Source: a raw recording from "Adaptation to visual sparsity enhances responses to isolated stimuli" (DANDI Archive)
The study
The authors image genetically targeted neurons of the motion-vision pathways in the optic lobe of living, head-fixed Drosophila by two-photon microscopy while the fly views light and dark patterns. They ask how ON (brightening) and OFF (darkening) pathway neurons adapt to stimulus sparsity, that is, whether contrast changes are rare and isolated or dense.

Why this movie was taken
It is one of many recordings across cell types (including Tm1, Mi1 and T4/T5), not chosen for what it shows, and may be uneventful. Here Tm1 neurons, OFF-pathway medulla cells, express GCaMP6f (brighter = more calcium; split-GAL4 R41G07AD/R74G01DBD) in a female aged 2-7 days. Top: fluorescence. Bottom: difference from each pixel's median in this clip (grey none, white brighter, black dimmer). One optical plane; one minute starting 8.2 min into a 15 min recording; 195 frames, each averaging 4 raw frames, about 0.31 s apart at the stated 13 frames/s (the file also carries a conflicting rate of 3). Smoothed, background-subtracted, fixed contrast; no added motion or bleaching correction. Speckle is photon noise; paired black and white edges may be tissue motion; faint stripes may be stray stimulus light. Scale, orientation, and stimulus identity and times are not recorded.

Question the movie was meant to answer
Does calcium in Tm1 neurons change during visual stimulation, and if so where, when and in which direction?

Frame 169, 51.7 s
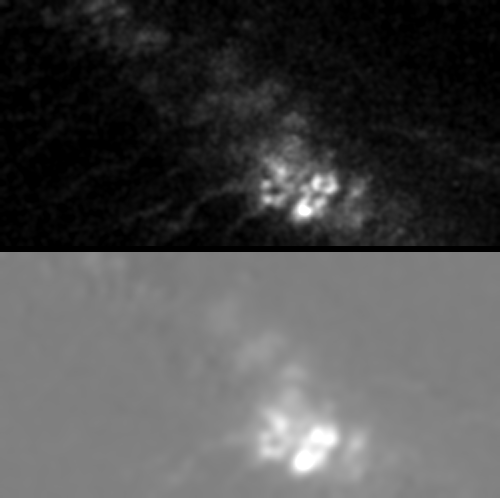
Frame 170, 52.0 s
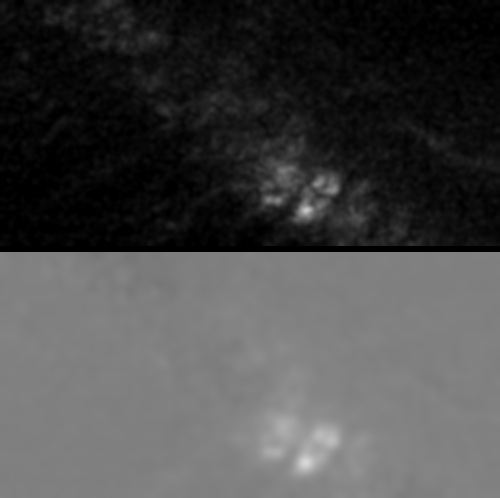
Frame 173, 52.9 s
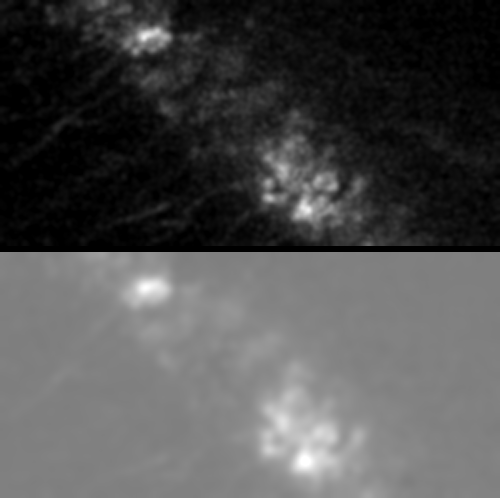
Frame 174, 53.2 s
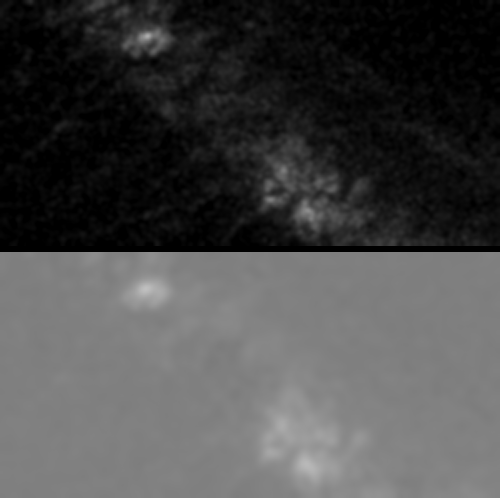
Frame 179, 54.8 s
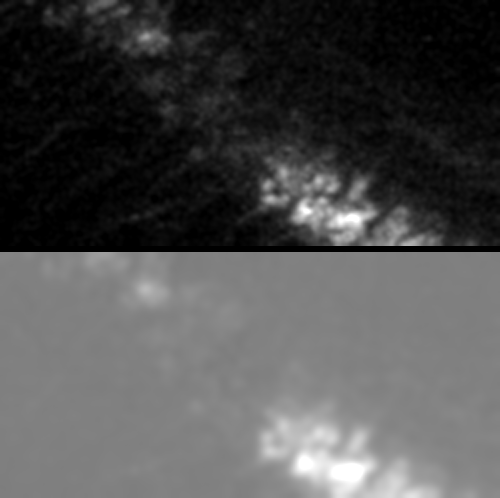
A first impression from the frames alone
First burst after about 20 s of near-silence is the highest, and the next two are smaller in the inner arbors. Frames: the group reaches the display ceiling at 51.7 s. By the notes, the inner arbors then reach only about two thirds to four fifths of that at 52.9 and 54.8 s. The outer arbors meanwhile get stronger, so the active centre moves outward. Established: Tm1 is an OFF relay, and the study asks about sparsity adaptation. Inference: the inner columns may adapt within 1-3 s of a sparse-to-dense change, or the dark contrast may simply have moved. The clipped first peak can only hide a larger difference.

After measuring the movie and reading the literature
Moving activity patch, not proven adaptation, after rest
After about 20 seconds of quiet, a group of fly visual neurons lights up three times in three seconds; the first flash is the brightest in four of the five parts measured, but the later drops are no larger than this group's usual flash-to-flash changes and the activity shifts along the tissue, so the cells are not shown to adapt.

Whether Tm1 cells adapted here cannot be tested: the stimulus log, matched contrast and full-rate traces are missing, and the clip holds one long quiet gap in one fly. What follows concerns five inner ROIs.

Tm1 cells relay local darkening, with neighbouring columns serving neighbouring points in space. A knot of arbors is almost silent for about 21 s (pooled maximum 52 raw units) and then fires at frames 169, 173 and 179. The first burst is the largest after the gap in 4 of 5 ROIs, though of the whole clip in only 3 of 5; ROI 5 peaks at the third burst. Pooled peaks fall to 0.85 and 0.75, well above photon noise. All three exceed any earlier event of this group (at most 394). The first reader's outward shift is absent at the second burst (349.5 to 342.9) and present at the third (390.9).

The third burst is best read as displaced. Its ratio to the first climbs along the band in 11 of 11 ordered bins, and still does so in three-frame sums (0.27 to 9.82). Its footprint correlates 0.39 with the first, against 0.92 for the second. Equally driven neighbours end at 0.71 and 1.04. Each frame averages 0.31 s, and in a simulation timing alone can cost a peak up to a third; the third burst was split over two frames, and summing raises its pooled ratio to 0.90. Averaging can therefore produce part of the reported drop, not the gradient.

The second burst is undecided. It has nearly the same footprint, is lower in 5 of 5 inner ROIs, and summing does not remove the loss (0.86). Against calling this adaptation, 3 of 13 comparable event pairs in the same group fall as far and 7 of 13 change as much either way, and ROI 5 recovers fully 1.8 s later. Responses after 8 s quiet in this clip are not generally larger than the next (8 of 16, median 0.99).

Evidence against me: in other3, later pulses of a train fall to 0.75-0.91, and responses after 8 s quiet exceed the next in 16 of 18 cases there and 7 of 10 in other2. Those comparisons mix stimuli; activity sweeps along the band in other3.

The abstract of the source reports sparsity-dependent responses; the paper could not be read. The nearest paper opened, PMC8371135, shows Tm1's confined OFF receptive field, which suits a positional account. Nothing new is established. Real peak differences, ordinary explanation favoured, cause untested.

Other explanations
1) Adaptation within 1-3 s (about 15% as main cause). For: burst 2 as above; later pulses decline in other3; interval-amplitude rank correlation is positive in both other Tm1 movies (0.21 and 0.56, stimuli mixed). Against: ROI 5 recovers at burst 3; pooled three-frame burst 3 over burst 2 is 1.05; interval-amplitude correlation here is -0.24 (shuffle sd 0.10), first-after-8-s ratio 0.99 with 8 of 16 below 1; ROI 5 gives 1.02 at frame 38 relative to 31.
2) Different contrast or size per event: cannot be separated from position without the log. ROI 7, far from the group, goes 53/506/270.
3) Stronger response after rest as a set: all three bursts exceed the earlier maximum about 1.7-2.3 fold. Sparsity-dependent gain or simply a stronger stimulus; untested, and not the reader's claim of decline.
4) Sampling phase alone (about 10%). For: simulated losses. Against: one frame should scale neighbouring arbors alike, but ratios at 179 run from 0.31 to 1.04, and ROI 8 stays at 0.70 in the three-frame sum at burst 2, below the simulated range.
5) Clipping, bleaching, movement: unlikely as main cause.

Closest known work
Nearest paper opened: PMC8371135 (passages): Tm1 GCaMP6f responds to dark bars in a constrained region of the screen and not to ON bars. Same cell and indicator family; supports a positional reading; no rest-history test in the passages read. What is left as new: nothing established.
Dandiset 001205 abstract (record, opened): sparsity-dependent responses in these pathways; stimulus classes, not three bursts.
PMC11450186 (passages): rapid luminance gain control emerges in Tm1 and Tm9; luminance, not time since the last event.
PMC2628722 (passages): lamina output grows over repeated naturalistic stimulation; voltage, other cells, opposite direction.
PMC7003801 (Matulis et al. 2020, contrast adaptation): attempted, not in the open collection; title seen only in a reference list, a lead.

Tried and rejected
Clipping as cause: rejected, it would hide the drop and few pixels clip. Drift: rejected as main cause. Duplicate frames: none. Selection on frame 169: ratios persist with other selections. General first-after-rest rule in this clip: not found. Sampling as sole cause: not enough for the gradient, which survives three-frame sums. Could the processing produce it? Averaging 4 raw frames can produce part of the peak differences; smoothing and per-frame background subtraction should not create a gradient along the band (inference); no projection was made; the one-minute excerpt leaves one gap and no repeat. Cross-movie rest intervals: stimuli mixed, not counted as decisive; other3's first-after-rest median 0.57 (16 of 18 below 1) and other2's 0.80 (7 of 10) go against my reading if taken at face value.

